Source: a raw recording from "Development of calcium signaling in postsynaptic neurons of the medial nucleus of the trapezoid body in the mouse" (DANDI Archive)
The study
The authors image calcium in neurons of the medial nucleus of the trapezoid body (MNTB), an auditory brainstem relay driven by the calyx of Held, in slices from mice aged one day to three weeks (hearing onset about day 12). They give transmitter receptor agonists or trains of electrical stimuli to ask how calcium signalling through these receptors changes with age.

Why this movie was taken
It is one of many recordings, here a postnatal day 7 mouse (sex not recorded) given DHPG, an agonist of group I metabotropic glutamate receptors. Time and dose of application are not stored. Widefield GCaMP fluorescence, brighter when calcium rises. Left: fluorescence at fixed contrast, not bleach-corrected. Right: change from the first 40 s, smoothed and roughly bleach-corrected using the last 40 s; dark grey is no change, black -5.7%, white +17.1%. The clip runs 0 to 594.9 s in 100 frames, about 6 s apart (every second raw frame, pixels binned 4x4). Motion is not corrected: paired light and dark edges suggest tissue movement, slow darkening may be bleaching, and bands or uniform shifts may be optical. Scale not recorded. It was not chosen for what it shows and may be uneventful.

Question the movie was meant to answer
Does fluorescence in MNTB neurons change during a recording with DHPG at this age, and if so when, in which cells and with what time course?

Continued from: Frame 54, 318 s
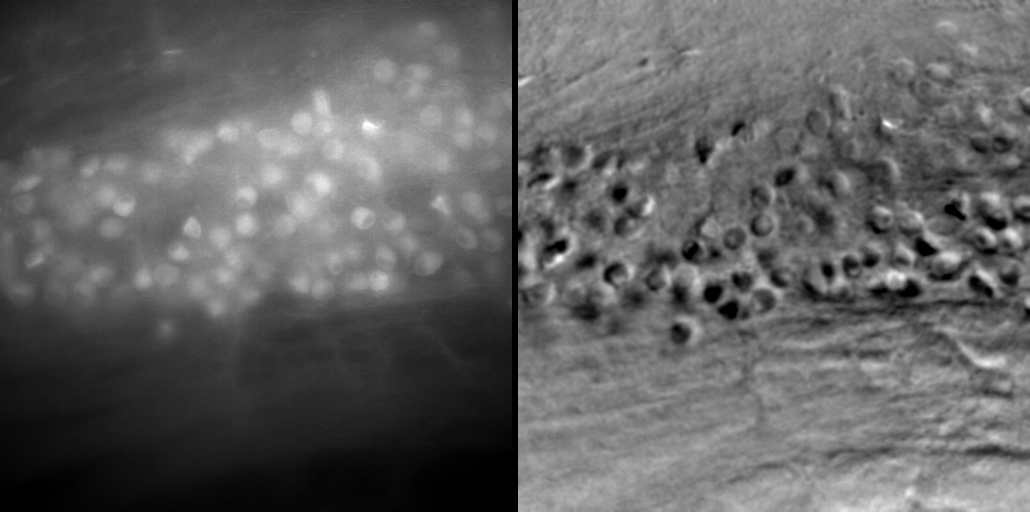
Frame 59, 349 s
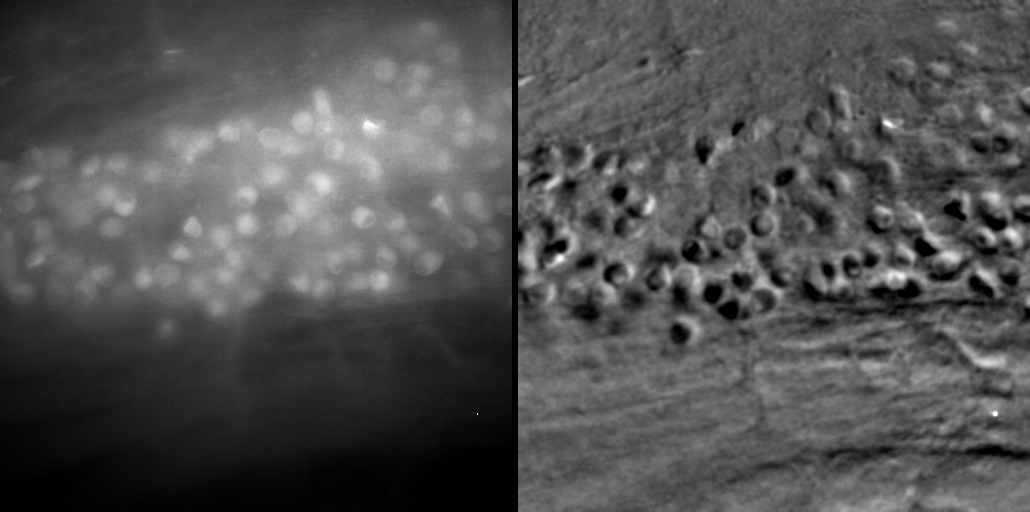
The MNTB neurons show no new calcium transient from 318 to 349 s, while the lift they shared with the surrounding tissue fades. Between 312 and 324 s uncorrected fluorescence falls by about 2.4% in the nucleus and 3 to 4% in the flanks, and the flanks go on dimming to 349 s. No soma outline appears in this loss, and cell-poor fibre tissue loses about as much light as the cell-rich band. That argues against neurons clearing a mGluR-driven plateau and fits a withdrawn solution or other optical change, perhaps drug washout; the movie does not record one.

The dark cluster at the fibre border, the isolated soma outside it, the pale angular cell and the bright round cell keep similar shading, although the tissue is still creeping slowly. Weak or brief signals could be missed.

A pinpoint flash among the fibres at 349 s is too sharp, in scattering tissue, to be a convincing axonal calcium event; it is probably a detector hit.

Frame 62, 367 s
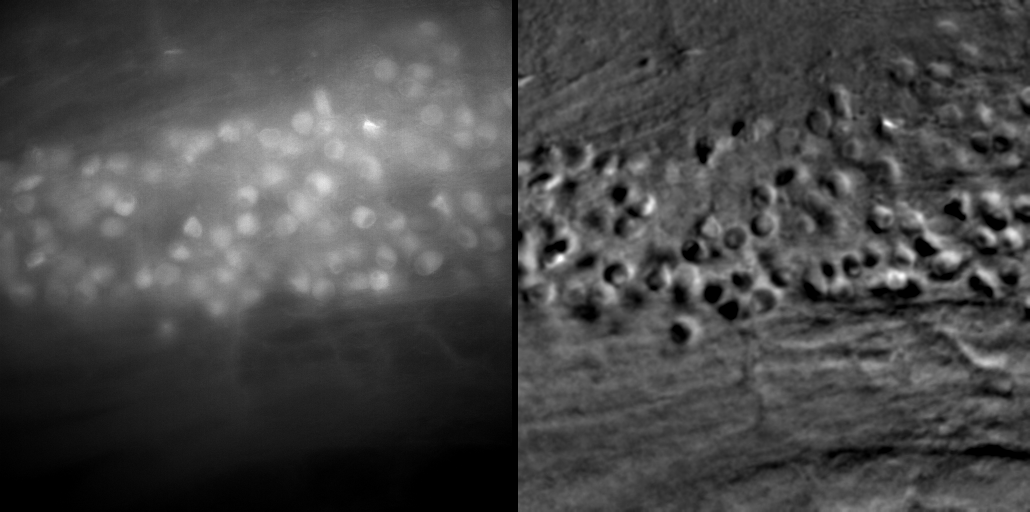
The MNTB neurons show no detectable calcium response from 349 to 367 s. The dark cluster at the fibre border, the isolated soma outside it, the pale angular cell and the bright round cell keep nearly the same shading. The slice is not fully at rest, since the somata continue a slow, even creep, but this is too gradual to imitate a calcium transient, and no soma has gained GCaMP signal relative to its neighbours. Transients like the three seen earlier, filling one cell within a single step, should have stood out; briefer events between samples could still be missed.

The tissue flanking the nucleus stays fairly even to 361 s, then dims on both sides within one 6 s step, with fibre contrast intact and the cell-rich band less affected, as in earlier stray-light fluctuations. The pinpoint flash among the fibres is gone by 355 s, with no afterglow or spread along an axon, which supports a detector hit.

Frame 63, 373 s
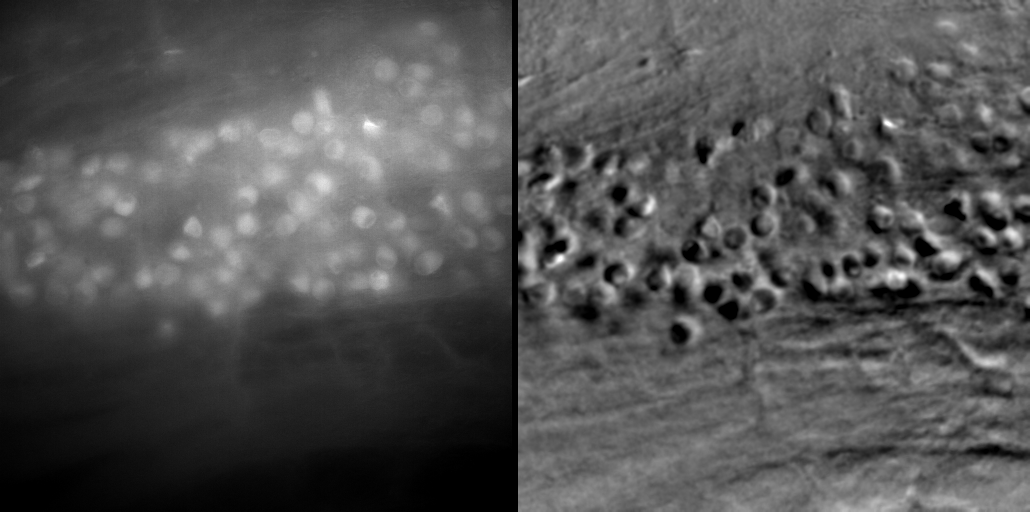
The MNTB neurons show no detectable calcium response to DHPG between 367 and 373 s. The dark cluster at the fibre border, the isolated soma just outside it, the pale angular cell and the bright round cell all keep their shading, so no soma has filled with GCaMP signal and none is recovering from a rise.

The tissue flanking the nucleus brightens again on both sides, most strongly far from the cell bodies, reversing the dimming seen at 367 s. Individual fibres, including the thin process running out from the nucleus, neither stand out more nor carry a travelling signal, as active axons or glial processes probably would. Fluctuating stray light therefore remains the better reading, with diffuse neuropil activity not formally excluded. The somata look alike with the haze low or high, so it is unlikely to be masking a sizeable response; whether DHPG has arrived is still unknown.

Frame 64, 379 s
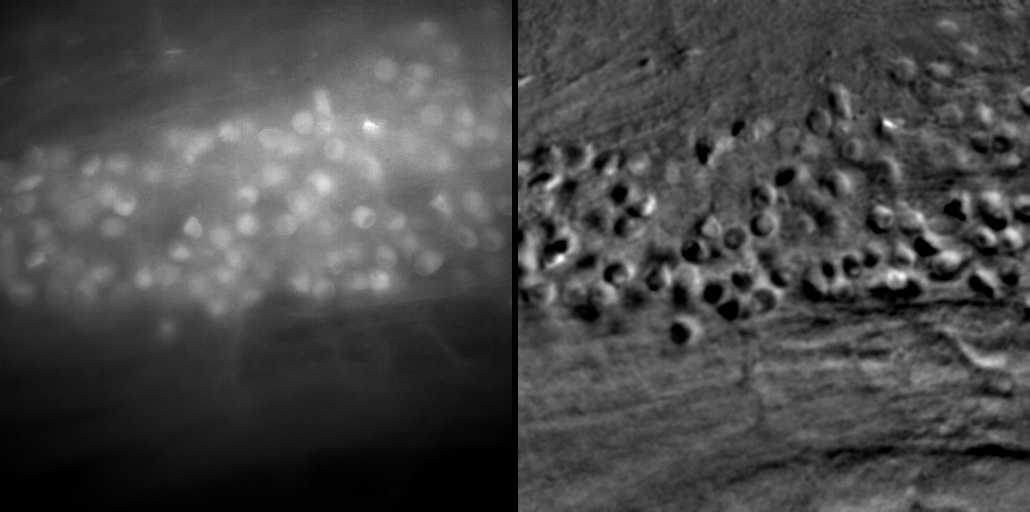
[379 s] The MNTB neurons show no detectable calcium response to DHPG between 373 and 379 s. The dark cluster at the fibre border, the isolated soma just outside it, the pale angular cell and the bright round cell all keep their shading, so no soma has gained GCaMP signal relative to its neighbours or begun to recover from a rise.

The tissue flanking the nucleus dims again on both sides, cancelling the brightening at 373 s, while the fibres and the thin process leaving the nucleus keep their contrast. Calcium clearance in axons or glia would probably leave some structures brighter for longer; this shared fall within one 6 s step again fits fluctuating stray light, though diffuse neuropil activity is not formally excluded. Well past the middle of the recording, the somata still do not show whether DHPG has yet to arrive or acts below what can be detected here.

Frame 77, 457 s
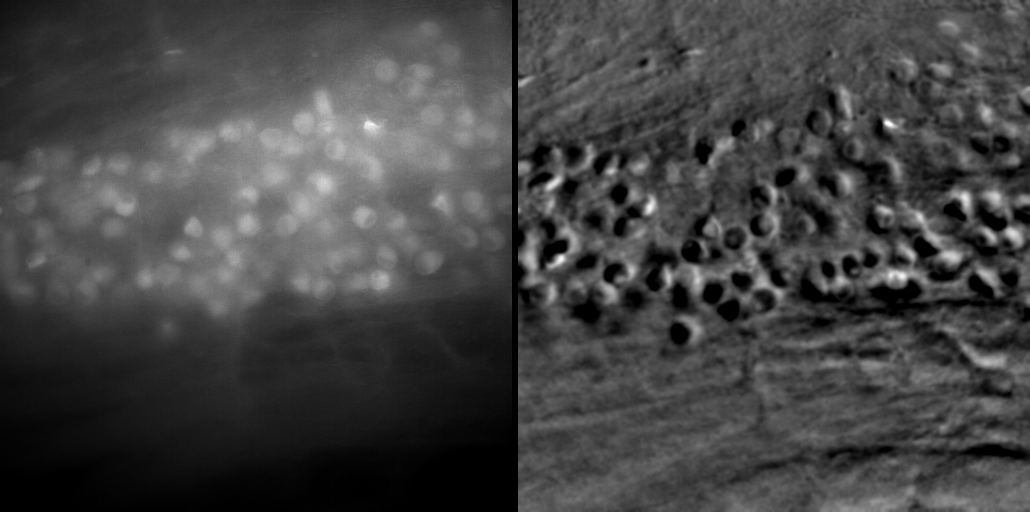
A bright triangular cell within the nucleus raises its calcium slowly from about 421 s. Its GCaMP signal climbs about 3.5% by 445 s and holds there to 457 s. The gain fills the cell's angular outline while its neighbours and its position barely change, so drift is an unlikely cause. A rise over some 25 s with a plateau differs from the one-step transients in the rounder somata; slow store release, sustained entry or failing calcium control in a stressed cell could each give it. It begins long after the shared lift faded, so a direct link to DHPG is doubtful. The shape could mean another neuron type or glia; identity is not shown.

Elsewhere several dark somata along the fibre border become slightly darker and broader. The slow creep of the tissue continues throughout, and this or bleaching explains them better than falling calcium. A tiny mottled patch between neighbouring somata becomes clearer from about 391 s without a soma outline, so it is probably part of the same shift.

The flanking haze is raised at 391 and 403 s, lowest at 421 s and partly back by 433 s, still behaving like stray light.

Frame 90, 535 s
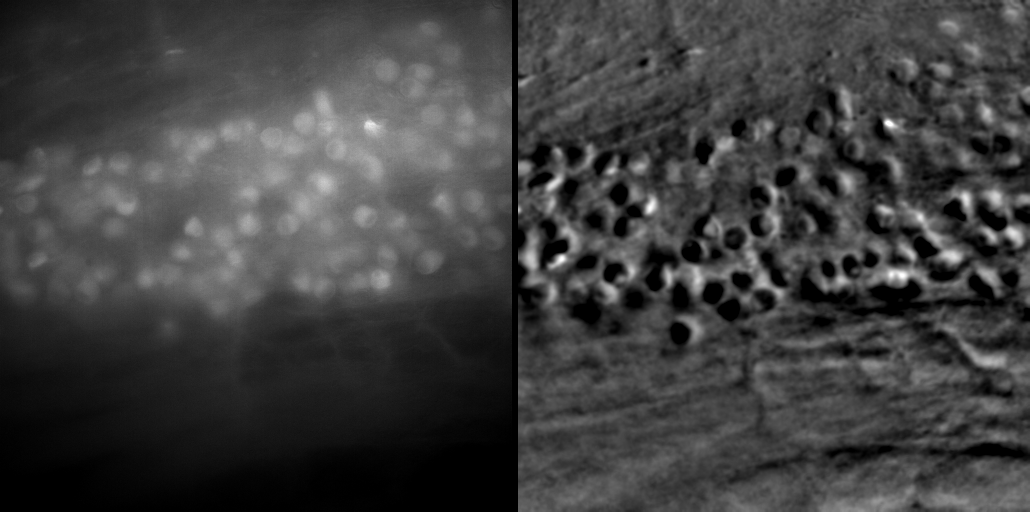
The triangular cell that had raised its calcium keeps its plateau until about 475 s and then recovers slowly, its signal falling from nearly 4% at 469 s to under 2% by 535 s. A decline over a minute or more suggests sustained release or entry being turned down rather than one brief spike burst. The other somata do not follow it: the dark cluster at the fibre border, the isolated soma outside it, the pale angular cell and the bright round cell keep almost the same shading.

The border somata look as if they have stopped darkening, but many are now at the darkest level that can be shown, while the tissue still creeps and the cells keep losing contrast. Continued drift and bleaching are therefore more likely than a steady state.

No shared rise appears in the uncorrected fluorescence during this stretch. A lone late cell is weak evidence for an mGluR response; few receptors, weak coupling to IP3 or depleted stores could each explain why most somata stay silent, and this movie cannot separate them.

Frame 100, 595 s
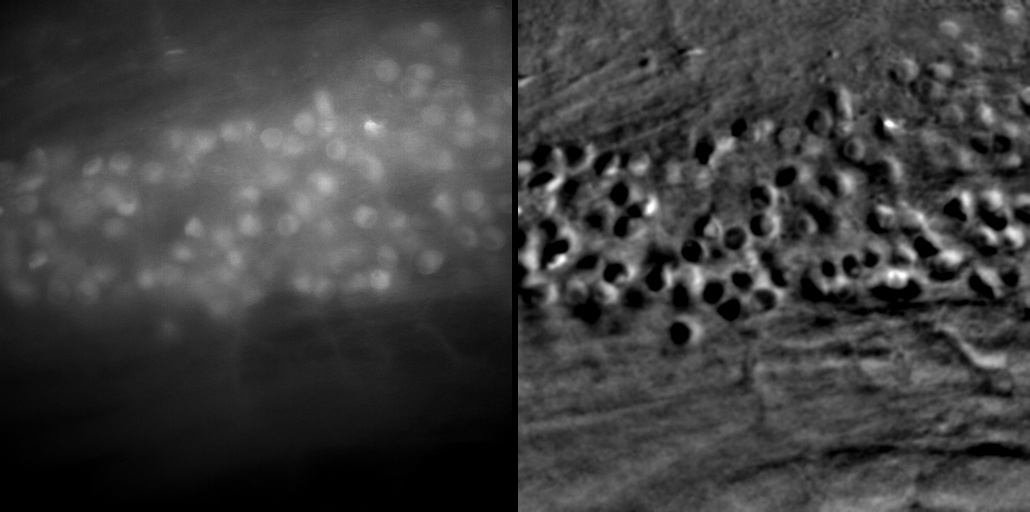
Most MNTB neurons end the recording without a response of their own. From 535 to 595 s the dark border cluster, the isolated soma outside it, the pale angular cell and the bright round cell keep their shading. The triangular cell's slow rise has almost gone by 595 s. Near it, a faint soma gains about 1.2% at 553 s and keeps most of it to the end; so small a step may be calcium but is uncertain. The flanking tissue dims at 583 s and is brighter again by 589 s, like the earlier stray-light fluctuations.

The dark centres and bright rims that began around 36 to 54 s never fully reverse. A lasting displacement explains most of them better than calcium release.

For this P7 slice, then, I find sparse, asynchronous calcium events in single cells: brief ones at 198, 216 and 270 s, and one slow rise after 421 s. The lift of the whole field from about 138 to 312 s follows no cells and is probably optical. None can be tied to DHPG without a drug time, and rare responses do not show that receptors are absent.

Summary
MNTB principal neurons are normally driven by the calyx of Held, a single giant glutamatergic terminal. DHPG bypasses it and activates mGluR1 and mGluR5, which in other work release stored calcium through IP3 and can open cation channels (PMC9265771). GCaMP-filled somata should then brighten as a peak, plateau or oscillations.

Only a few cells did so, each alone. The soma beside the small angular neuron dimmed from 48 s, then rose about 2.9% at 198 s and lost half of that in roughly 24 s. A round soma rose 1.8% at 216 s, and a blurred soma at the outer margin 1.9% at 270 s; both recovered faster. A triangular cell rose about 3.5% between 421 and 445 s, held, and declined slowly to 595 s.

The whole field also brightened from about 138 s, stayed raised and fell from 312 s. It gained similar absolute light in the bright nucleus and dim flanks, so an optical or solution effect is likelier than neuronal calcium. A separate haze flickered within 6 s in straight bands ignoring the tilted nucleus, probably stray light. Continuous drift and bleaching gave most somata dark centres and bright rims; a jump at 294 s had reversed by 300 s.

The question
Fluorescence does change in individual neurons, with the cells, onsets and time courses above, but the movie cannot say whether DHPG caused it. Most somata did not respond: between 102 to 132 s and 150 to 174 s, none of 71 measured gained more than about 1% over its surroundings. The three brief transients all fell within the field-wide lift. Five other DHPG recordings from this set begin similar lifts at about 110 to 150 s, so it may mark drug delivery, but three events are too few to link to it. The triangular cell rose about 110 s after the lift began to fall. Weak responses, events between samples, or a diffuse signal shared by all tissue remain possible. This is not evidence that receptors are absent.

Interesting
First, the brief transients struck single cells 18 to 54 s apart, with no neighbour joining. DHPG may recruit the few neurons with enough receptor or filled stores, or these may be spontaneous. That they are calcium is fairly sure, the cause is not. Faster imaging with a vehicle run, mGluR blockers and tetrodotoxin would separate them.

Second, the triangular cell is angular among round somata and has the slowest rise. It could be another neuron type, glia, or a damaged cell losing calcium control. The time course is clear, the identity is not. Cell-type markers and a viability dye would help.

Third, the tissue drifted throughout and by the end seems to have contracted by about 1% in the plane of view, which makes simple swelling less likely. Mechanical settling is as plausible as a drug effect, and focus change could mimic it. Confidence in movement is high, in any physiological cause low. Vehicle-only recordings, z-stacks and a calcium-insensitive volume marker would test it.

